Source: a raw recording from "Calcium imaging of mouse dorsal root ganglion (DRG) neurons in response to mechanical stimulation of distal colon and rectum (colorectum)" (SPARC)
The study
The authors image whole DRGs (T12 to S1) ex vivo, still connected to the colorectum, in 32–34°C Krebs solution. They apply distension, mucosal shear and then chemicals to the colorectum to characterize its sensory neurons and map where they lie.

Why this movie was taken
It is one of many recordings collected across animals, ganglia and stimuli, and was not chosen for what it shows. It films the L1 DRG of a 13.5-week male (saline group). VGLUT2 neurons express GCaMP6f (brighter when calcium rises); only a small share of a ganglion's neurons serve the colon. The stimulus, read from the file name, is fluid flow along the colorectal lining (20–30 ml/min in the protocol); onset is not recorded. Top: widefield fluorescence, reduced in size. Bottom: same field, aligned, rise over baseline relative to surroundings (black none, white 6%), lightly smoothed; it hides field-wide changes, and focus shifts, movement or drifting debris can light it up. Rings or crescents there when tissue shifts are probably dust on the optics. 180 frames, one in 10 of 1800, so brief events can be missed. No time stamps (complete recordings last about 30–35 s) or scale.

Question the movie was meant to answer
Do any neurons in this ganglion change calcium during mucosal shear, and if so where and when?

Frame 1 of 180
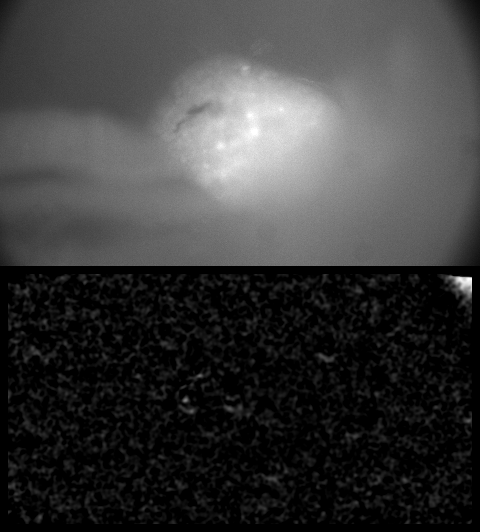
The L1 dorsal root ganglion holds the cell bodies of sensory neurons, each sending one axon branch to the periphery and another to the spinal cord. The few that serve the colon reach it through the splanchnic nerves at this level. When fluid shears the colonic lining, mechanically gated channels in their endings should depolarize them. Spikes then travel toward the cord and can invade the soma, where voltage-gated channels admit calcium. GCaMP6f in VGLUT2 neurons, most of them glutamatergic afferents, reports that entry, typically rising within a fraction of a second and fading over about a second or less after firing stops, so a responder should appear as a compact, cell-sized flash.

One soma may already be active as the movie opens. A small compact rise, about 3%, sits at the nerve-side margin just below the dark streak, inside a faint arc; calcium left from spikes fired before recording began would look like this. The rest of the ganglion is quiet. Its packed somata give a diffuse glow, and a handful stand out, probably through strong expression, high resting calcium or shallow position; brightness alone does not show firing. The blurred cord beside it is probably a root or nerve, and the dark streak may be a blood vessel. Other faint crescents look like slight movement, and the strong corner signal lies off the tissue. Whether shear has begun is unknown.

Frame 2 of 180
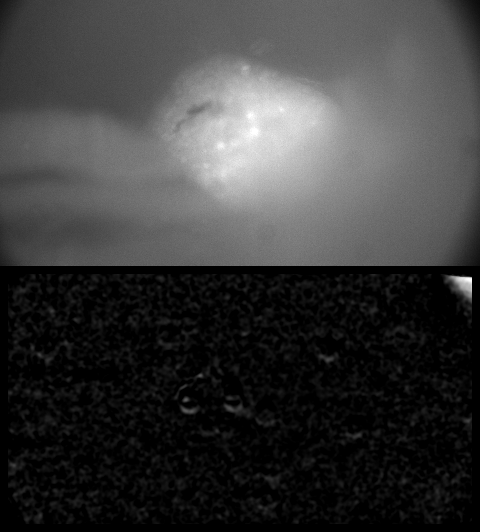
The marginal soma still carries raised calcium, while the rest of the ganglion shows no convincing response. If this recording ran the usual 30–35 s, only about 0.2 s has passed. The soma's compact rise stays about 3% above its quiet level and looks weaker on the rise map, as expected if the sensor is reporting the tail of spikes fired before recording began rather than new entry. The few bright cell bodies elsewhere keep essentially the same intensity.

The arcs are a different kind of signal. They stay where they were and become cleaner crescents, one partly ringing this soma. Calcium entering a soma should fill a compact cell-sized patch, as the small spot does; paired arcs with dark interiors fit dust on the optics, exposed as the tissue shifts slightly. That shift could come from bath flow or from the colon pulling on its attached nerves, so it does not show that shear has begun. Other colonic afferents here may be silent, unstimulated, or too deep or weakly active to detect.

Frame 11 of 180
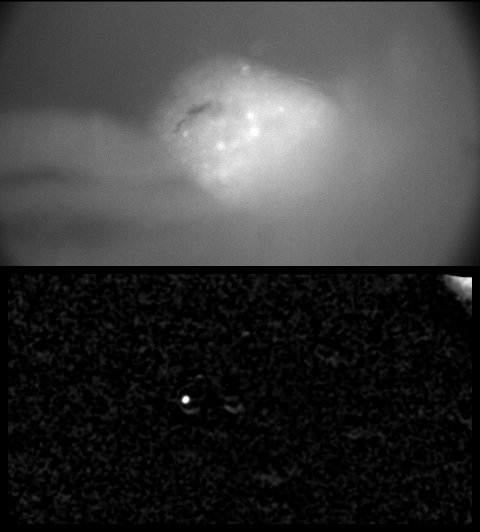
The marginal sensory neuron has fired again and more strongly, the clearest response so far. Its soma, just below the dark streak, lets its opening calcium signal fall to near background by frame 5. It then jumps at frame 7 and again at frame 9, reaching about 11% above its quiet level at frames 10–11, roughly 0.7 s after onset at the usual rate, and now stands out in the raw fluorescence too. The signal is compact and cell-sized, and it grows while the neighbouring crescents fade, so tissue shift is a poor explanation.

GCaMP6f reports a single spike as a quick rise and decay, and in similar ganglia it separates spikes up to about 4 Hz before they merge [PMC6513768]. This stepped climb therefore suggests repeated firing, with voltage-gated calcium entry outpacing clearance. The neuron may be a colonic afferent driven by shear, but spontaneous firing is possible because flow onset is unknown and it was probably already active when the recording began. Other somata show nothing comparable, as expected if few serve the colon.

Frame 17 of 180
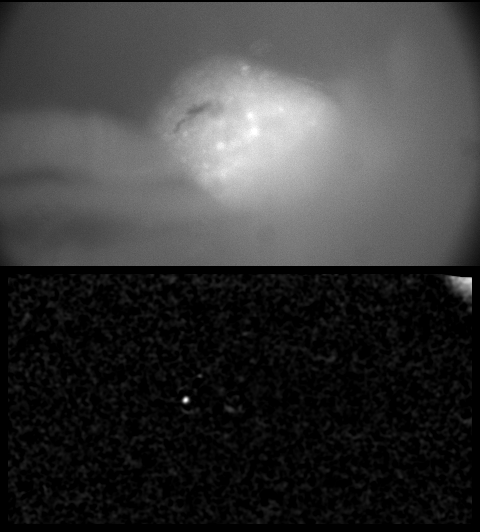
The responding neuron has fired a second, smaller volley and is now clearing calcium. Its soma falls from about 11% above its quiet level at frame 10 to about 6% at frame 13, rises again to about 9% at frame 15, then drops below 6% at frame 17. At the usual rate the dip and rebound take under a second. The rise map tops out at 6%, so it shows a plateau where the raw fluorescence shows two peaks.

The rebound means new spikes reopened voltage-gated calcium channels before the first load was gone. Firing has since slowed or stopped, letting membrane calcium pumps, Na⁺/Ca²⁺ exchange and uptake into ER and mitochondria outpace entry. If shear is driving the cell, the waning would suggest adaptation, but spontaneous bursting fits equally well.

The nearby arcs do not follow this rebound; overall they fade through the interval, which supports a neuronal source. No second neuron has joined.

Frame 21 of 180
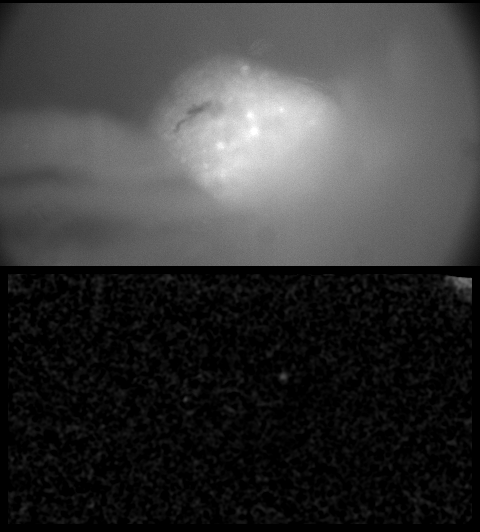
The first neuron has cleared most of its calcium, and a second appears to be starting to respond. The first soma's signal shrinks step by step from frame 17 to near background at frame 21, under a second at the usual rate. This smooth fall is what calcium clearance and GCaMP6f unbinding would produce once firing stops, with no sign of a renewed burst.

Across the ganglion, away from the nerve-side margin, a soma already visible in the raw fluorescence shows a weak rise at frame 20 and a clearer one at frame 21. Its signal is round, cell-sized and grows while the movement crescents fade, so calcium entry is the likelier cause, though a slight focus change could brighten such a cell. The rise is well below the first neuron's, perhaps reflecting only a few spikes so far.

The two cells are not synchronized. Shear reaching separate endings, or endings with different thresholds, could stagger them, but so could independent spontaneous firing.

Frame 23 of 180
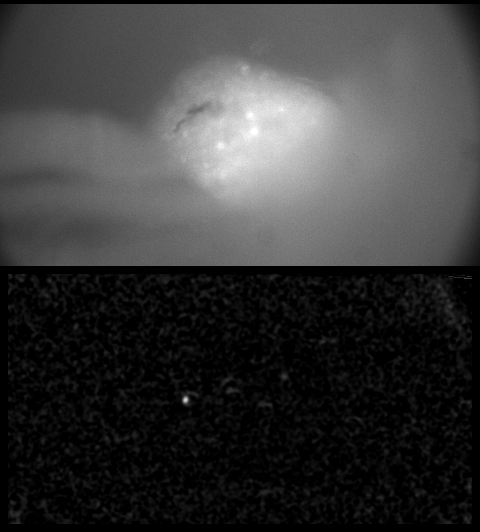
The first neuron has begun another calcium rise before fully settling from its last one. Its soma, near background at frames 21–22, jumps by about 5% at frame 23, within a single sampled interval or about 0.2 s at the usual rate. A climb this fast means one or more new spikes, so the earlier fall was a pause rather than lasting adaptation or exhaustion. The tissue shifts at frames 21–22 and the crescents return with reversed curvature, but it has settled by the time the soma jumps, and the crescents stay far weaker. Displacement alone is therefore a poor explanation, though a mechanical nudge that evoked the spikes cannot be excluded.

The second neuron does not build as its onset suggested: its weak rise holds at frame 22 and fades at frame 23. One or a few spikes could produce such a brief transient, though a small focus change accompanying the shift is now harder to exclude.

Repeated bursting could reflect fluctuating shear on one ending or an intrinsic rhythm; without flow timing, either is possible.

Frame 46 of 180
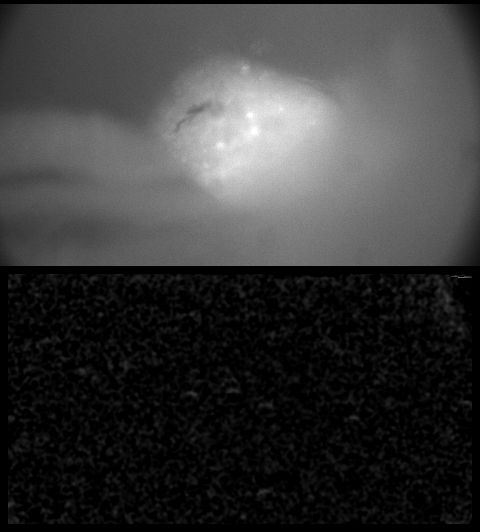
Two sensory neurons fire in separate episodes, then both fall quiet. The second neuron, across the ganglion, does build after all: its soma is strongly lit at frames 27 and 31, reaching about 4%, fades at 35 and is nearly gone by about 40. That corrects my frame 23 reading of a brief transient, and a focus change is now less likely, since the other bright somata stay flat and the tissue holds its position. At the usual rate its signal lasts three to four seconds, so it probably fired repeatedly.

The first neuron clears its second rise by frame 31, jumps to about 5% at frame 36, only a little below that rise, and is back at background by about 43. The jump takes a single sampled interval and the decay about a second, so a short volley or even one spike could be enough. Its bursts are unevenly spaced and out of step with the second cell, arguing against a shared trigger, but not against shear reaching endings at different times.

A faint spot near the second neuron at frame 27, under 2%, may be a third, weakly active cell. By frame 46 only movement crescents remain, so firing has probably paused.

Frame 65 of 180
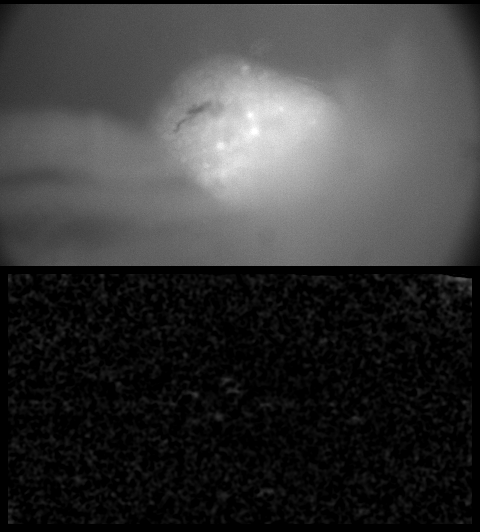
The first sensory neuron fires once more, briefly, and then falls quiet along with the second. Its soma is silent at frame 46, rises from frame 47 to nearly 5% at 48, and is back at background by about frame 53, so the whole transient fits in little more than a second at the usual rate. One or a few spikes would explain so brief a rise.

Its successive peaks have become smaller, from about 11% to 7, 5 and 5%, and no further one appears through frame 65. That could reflect adaptation to continuing shear, a flow that has weakened or stopped, or a spontaneous burst winding down; without flow timing, none can be excluded. A brief event could also fall between sampled frames.

The second neuron shows no renewed rise. From about frame 59 a faint spot creeps up on another soma that already stands out in the raw fluorescence, reaching only 1–2% by frame 65. Its slow onset is unlike either neuron's transients, so it is not yet a convincing response.

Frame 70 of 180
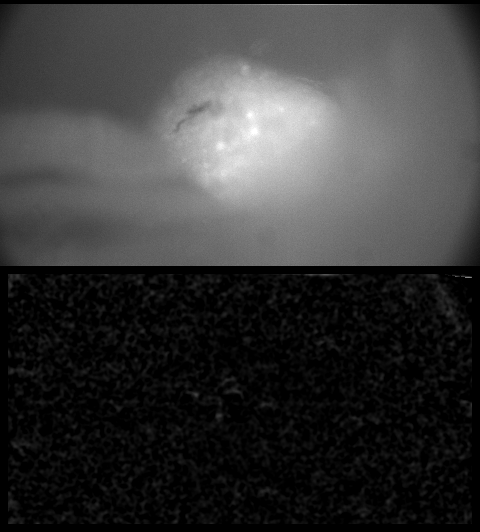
The ganglion stays quiet: neither sensory neuron that fired earlier raises its calcium again through frame 70, about a second at the usual rate. Their resting somata imply that firing has stopped, or has dropped to isolated spikes too weak or brief to register in this sampling. Since GCaMP6f had already fallen to background after the last transient, by about frame 53, this is a true pause in detectable activity rather than slow clearance.

The faint spot on the already bright soma, which I left open at frame 65, persists. It wavers at frames 67–68 and strengthens again by frame 70, still only about 2%, while the other bright somata stay nearly flat and the tissue holds its position. A gross shift therefore does not explain it. Low-rate firing, with calcium entry slightly ahead of clearance, could raise it this slowly; so could a small tilt or focus drift acting on the edge of a bright cell. No fast step yet marks it as firing. The stronger signal at the field edge lies off the ganglion and is not neuronal.

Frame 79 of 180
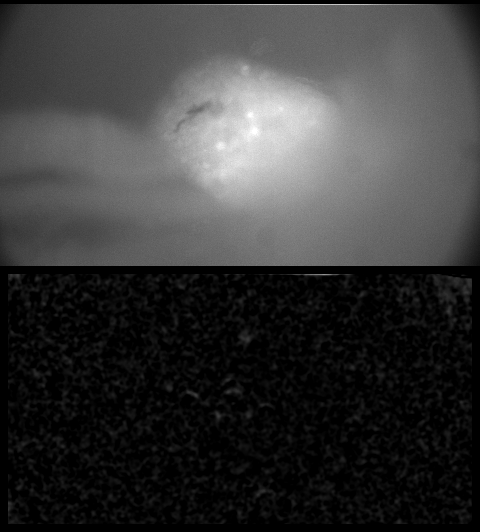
The ganglion's sensory neurons remain largely quiet, with no return of the strong calcium bursts seen earlier. One change is at an already bright soma on the ganglion's margin, beyond the dark streak. A faint patch emerges there around frames 75–76 and persists through frame 79, close to a second at the usual rate. A few spikes, or slow low-rate firing that lets calcium enter slightly faster than it is cleared, could produce so small a rise. It is weak and diffuse, however, and this curved edge was brighter still in the opening frames, when the tissue sat in a different position, so tilt or focus drift is at least as likely.

The weak spot on the other bright soma, noted at frame 65, reaches nearly 3% around frame 75 and stays up at about 2% through frame 79 rather than fading. It is compact and is not matched by the brightest neighbouring somata, but it has risen over about three seconds without a sharp step. Sustained low-rate firing or a slow focus drift could each do this. A clear fast rise and decay would favour firing at either cell.

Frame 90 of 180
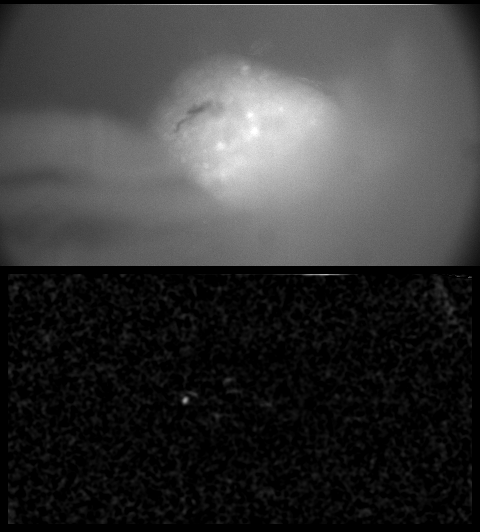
The first sensory neuron has fired again after a long silence. Its soma, at background through frame 85, lights weakly at frame 86, strongly at frame 88 and less at frame 90: a rise within about half a second at the usual rate, followed by the start of decay. A short volley of spikes would admit calcium this quickly, with clearance overtaking entry once firing slows. The compact signal far outgrows the crescent beside it, which barely changes, so movement is unlikely.

The neuron had shown no detectable rise since about frame 52, some six seconds. Its recovery weakens my earlier idea of activity simply winding down: the neuron can still fire strongly after a pause. Renewed or fluctuating shear could re-excite its ending, but irregular spontaneous bursting fits too.

The second neuron stays quiet. The faint patch at the marginal soma lingers to frame 83 and is gone by 85, without ever becoming a clear transient, so weak firing there remains unproven.

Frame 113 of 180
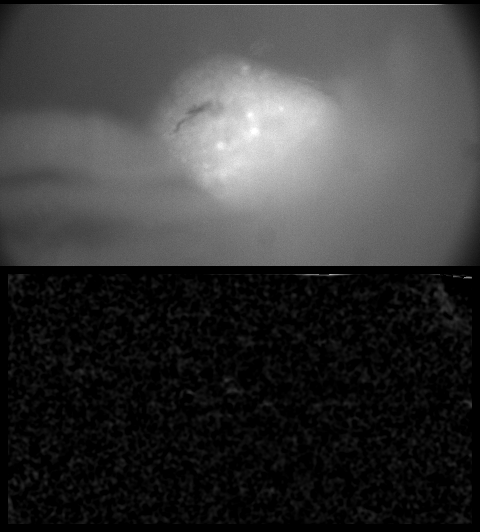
The first sensory neuron's renewed firing proves to be a cluster of bursts rather than the single short volley I suggested at frame 90. Its soma is dimmer at frame 90, strongly lit at 94, weaker at 98, bright again at 101 and 105, nearly gone at 109 and at background by 113. Each rebound means new calcium entry overtaking clearance, probably from volleys separated by about half a second to a second at the usual rate. The fall after frame 105 takes about a second, so firing probably stopped soon after it. Bursts, silence and bursts again could follow fluctuating shear or an intrinsic rhythm.

The bright soma toward the ganglion's interior is at its strongest here, about 3% around frames 95–105, and has roughly halved by 109. Its rise began well before this cluster and shows none of the cluster's steps, so it is not following the first neuron's bursts. The signal is compact and other bright somata stay nearly flat, so sustained low-rate firing in another neuron is possible, but a small focus change in so bright a cell remains possible too.

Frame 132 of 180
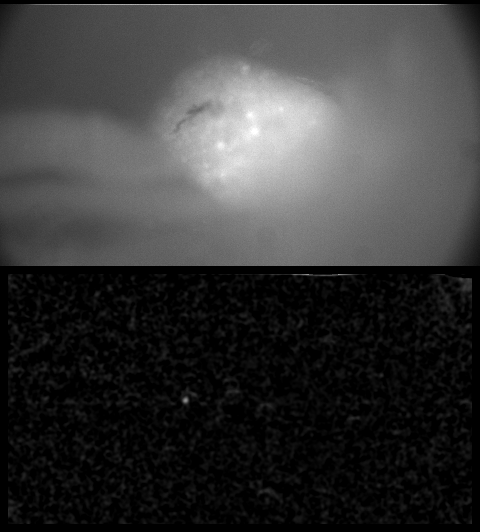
The first sensory neuron resumes firing after another pause, in at least two separate episodes. Its soma is at background at frames 113, 116 and 119, rises from 121 to about 6% at 122, is back at background by 126, reaches about 5% at 129 and is fading at 132. The nearby crescent is present at 116 and 119 without any rise in the soma, so tissue movement is again a poor explanation.

At the usual rate, the first transient lasts about a second and clears in roughly half a second. That suggests a brief volley and a small calcium load, which pumps and exchangers can remove before the next volley. The cell thus repeats its pattern of bursts about a second apart, separated by longer silences, with no sign of lasting fatigue. Fluctuating shear or an intrinsic rhythm could still set this pattern.

The second neuron stays silent. The bright interior soma sinks back to baseline by about frame 123 just as these bursts begin, weakening the idea that both are recruited together.

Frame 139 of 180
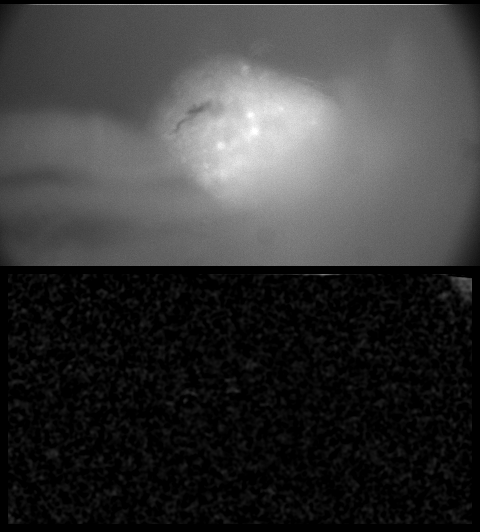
The first sensory neuron fires again before its previous calcium load has cleared, then falls quiet. Its soma, still lit at about 2% at frame 132, jumps to 7% at frame 133, then dims steadily from 134 and is close to background by 139. The fading I described at frame 132 was therefore a dip between volleys, not the end of the episode.

At the usual rate the rise fits within one sampled interval, about 0.2 s, and the fall takes about a second, halving in roughly 0.5 s. New spikes probably reopened voltage-gated calcium channels while the soma was still extruding the earlier load. Once firing stopped, pumps and exchangers brought calcium down, with GCaMP6f's own unbinding setting part of the decay. The neighbouring crescent remains at frames 137–138 as the soma darkens, so movement does not explain the signal.

No other soma joins, including the second neuron. A brief stimulus reaching one ending could produce this, as could intrinsic bursting; the strengthening corner signal lies off the ganglion and is not neuronal.

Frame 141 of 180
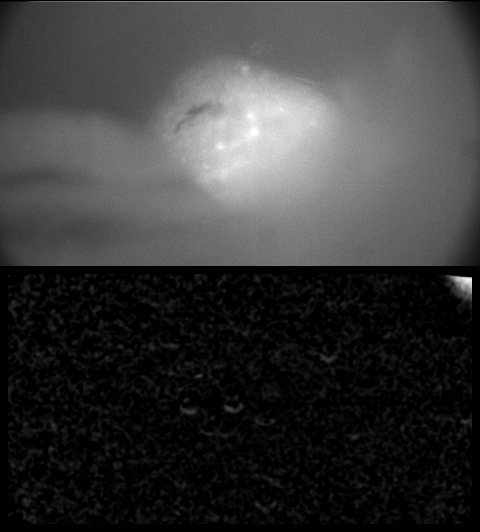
The sensory neurons stay quiet while the ganglion itself shifts. No soma gains a convincing calcium rise over these roughly 0.4 s at the usual rate. The first neuron remains near background after its last volley, with only a faint fleck at its position in frame 141, weaker than the crescent beside it and not yet evidence of a spike. The second neuron is still silent.

The crescents sharpen together from frame 140 to 141 and curve the same way, including one near the ganglion's tapered end. Several separate neurons would not light as matching arcs, so this is a shared displacement. Bath flow, or the colon pulling on its attached nerves, could move the ganglion this quickly, but neither source can be identified here. This small shift has not been followed by clear firing so far, which again suggests that the first neuron's bursts are not simply movement artefacts. The brightening corner lies off the tissue.

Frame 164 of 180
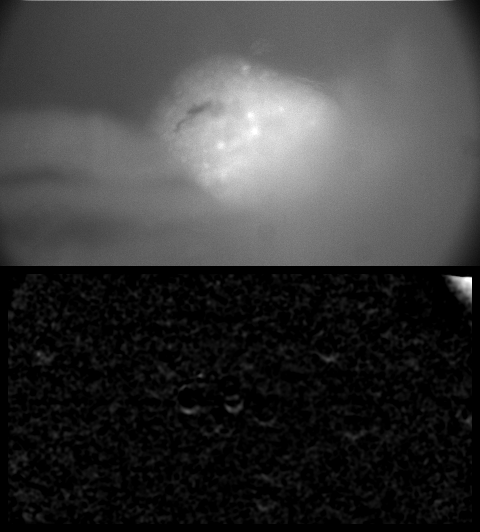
The first sensory neuron fires twice more in quick succession, then falls quiet for the rest of the interval. Its soma rises from frame 142 to about 6% at 143 and decays; the faint spot at frame 145 is that decay. It jumps again to nearly 7% at 148–149 and is close to background by about 153. At the usual rate the two transients are about a second apart and each clears in roughly a second, so each calcium load was probably small, from one or a few spikes, leaving pumps and exchangers to remove it.

The tissue shifts at frame 140 and slightly again at 146, and each shift is followed by a transient within about 0.4 s, so a shared mechanical trigger cannot be dismissed. The cell has also fired repeatedly while the tissue held still, however, and the crescents persist and round into a partial ring by frame 164 while the soma stays dark for about two seconds. Displacement alone neither mimics nor is needed for its bursts. The second neuron remains silent, and no other soma joins.

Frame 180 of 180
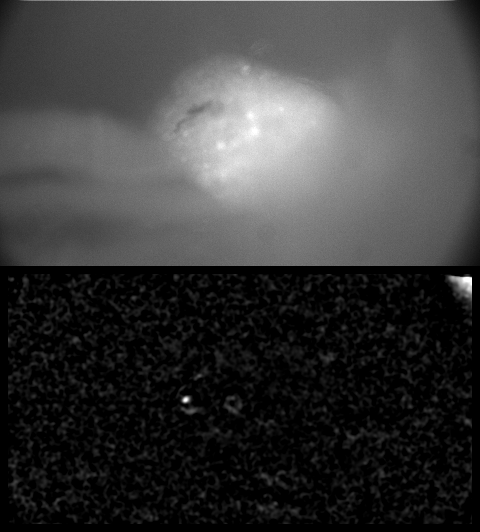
The first sensory neuron enters another sustained firing episode, and the recording ends as its calcium rises again. Its soma is dark at frame 164, jumps to about 5% at 167, sags, climbs to about 7% at 171 and nearly 8% at 175, falls to about 2.5% at 179 and jumps back above 7% in the last frame. At the usual rate it stays lit for over two seconds, longer than a single brief volley should last, so repeated spikes are renewing calcium entry. The fall before the last frame is a gap of under a second between volleys, not the end of the episode. The adjacent crescent changes little as the soma brightens, so the source is neuronal.

An episode this long so late argues against lasting fatigue. No other soma joins, and the second neuron stays silent after its single early episode.

This ganglion thus shows one neuron firing in recurrent bursts and one transient responder, with weaker candidates unproven. Shear could drive them, but without flow timing or a no-flow comparison, spontaneous firing remains possible.

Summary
Dorsal root ganglion somata sit beside the axons that carry colonic signals toward the cord. Spikes invading a soma open voltage-gated calcium channels, GCaMP6f reports the rise, and pumps, exchangers and stores then clear it. Times assume about 0.18 s per sampled frame.

Most of this L1 ganglion stayed quiet. One neuron at the nerve-side margin, below the dark streak, was already slightly raised at frame 1. It fired two overlapping volleys at frames 7–21 (peak about 11%), then gave smaller transients at 23, 36 and 48 (4–9 s). After about six silent seconds it fired in clusters at frames 86–109 (15–20 s), 121–139 (22–25 s) and 142–153 (25–28 s). It was active again from 167, with a fresh rise in the last frame. Its transients often jump within one sampled interval and decay with a time constant near 0.5 s, so each could be one or a few spikes; in similar ganglia GCaMP6f resolves single spikes up to about 4 Hz [PMC6513768]. A second neuron, across the ganglion, responded once, at frames 20–40 (about 3.5–7 s, peak 4%). Tissue shifts produced crescents but did not account for either soma's signal.

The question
The movie answers this partly. It shows where and when calcium changed: one neuron responded repeatedly and a second once (clearest at 26–34). The first neuron's silence at frames 54–85 gives a baseline within the recording. A bright interior soma rose slowly to about 3% between frames 59 and 122, and a marginal soma brightened at 75–83; both remain unproven, because slight focus or tilt could explain them. The movie cannot show that shear caused the activity or that either cell serves the colon: flow onset is unknown and there is no flow-free recording. Other recordings of this ganglion help a little. The first neuron also fires in a second shear recording and in one of two recordings probably of distension, so its firing is not specific to shear. The second neuron rises in both shear recordings and stays flat in both distension ones. Deep cells and brief events may be missed.

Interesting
1. The first neuron fires in recurrent clusters and still responds strongly at the end. This could mean an ending that follows fluctuating shear or local colonic contractions, or an intrinsically bursting cell. I am confident of the recurrence, not of its cause. Mucosal afferents are generally silent at rest and rare in the splanchnic nerves [PMC6288476], so a cell active under both stimulus labels and at the start of recording does not look like a purely mucosal one. Timed flow with colonic movement recorded alongside, then cutting the splanchnic nerve, would separate these.

2. The second neuron is the better candidate for a shear-selective afferent, because it is active only in the two shear recordings. Confidence is low: its rises are small and slow, and only four recordings were compared. Repeated shear and distension with known onsets, plus retrograde colonic tracing, would test it.

3. Resting brightness predicts activity poorly: the most active soma is inconspicuous at rest, while several bright ones show no convincing rise. Those cells may express more sensor, lie shallower, serve other organs or hold raised calcium. I am fairly sure of the mismatch. A calcium-insensitive reference fluorophore and a final depolarization with high potassium would distinguish expression, depth and cell health.

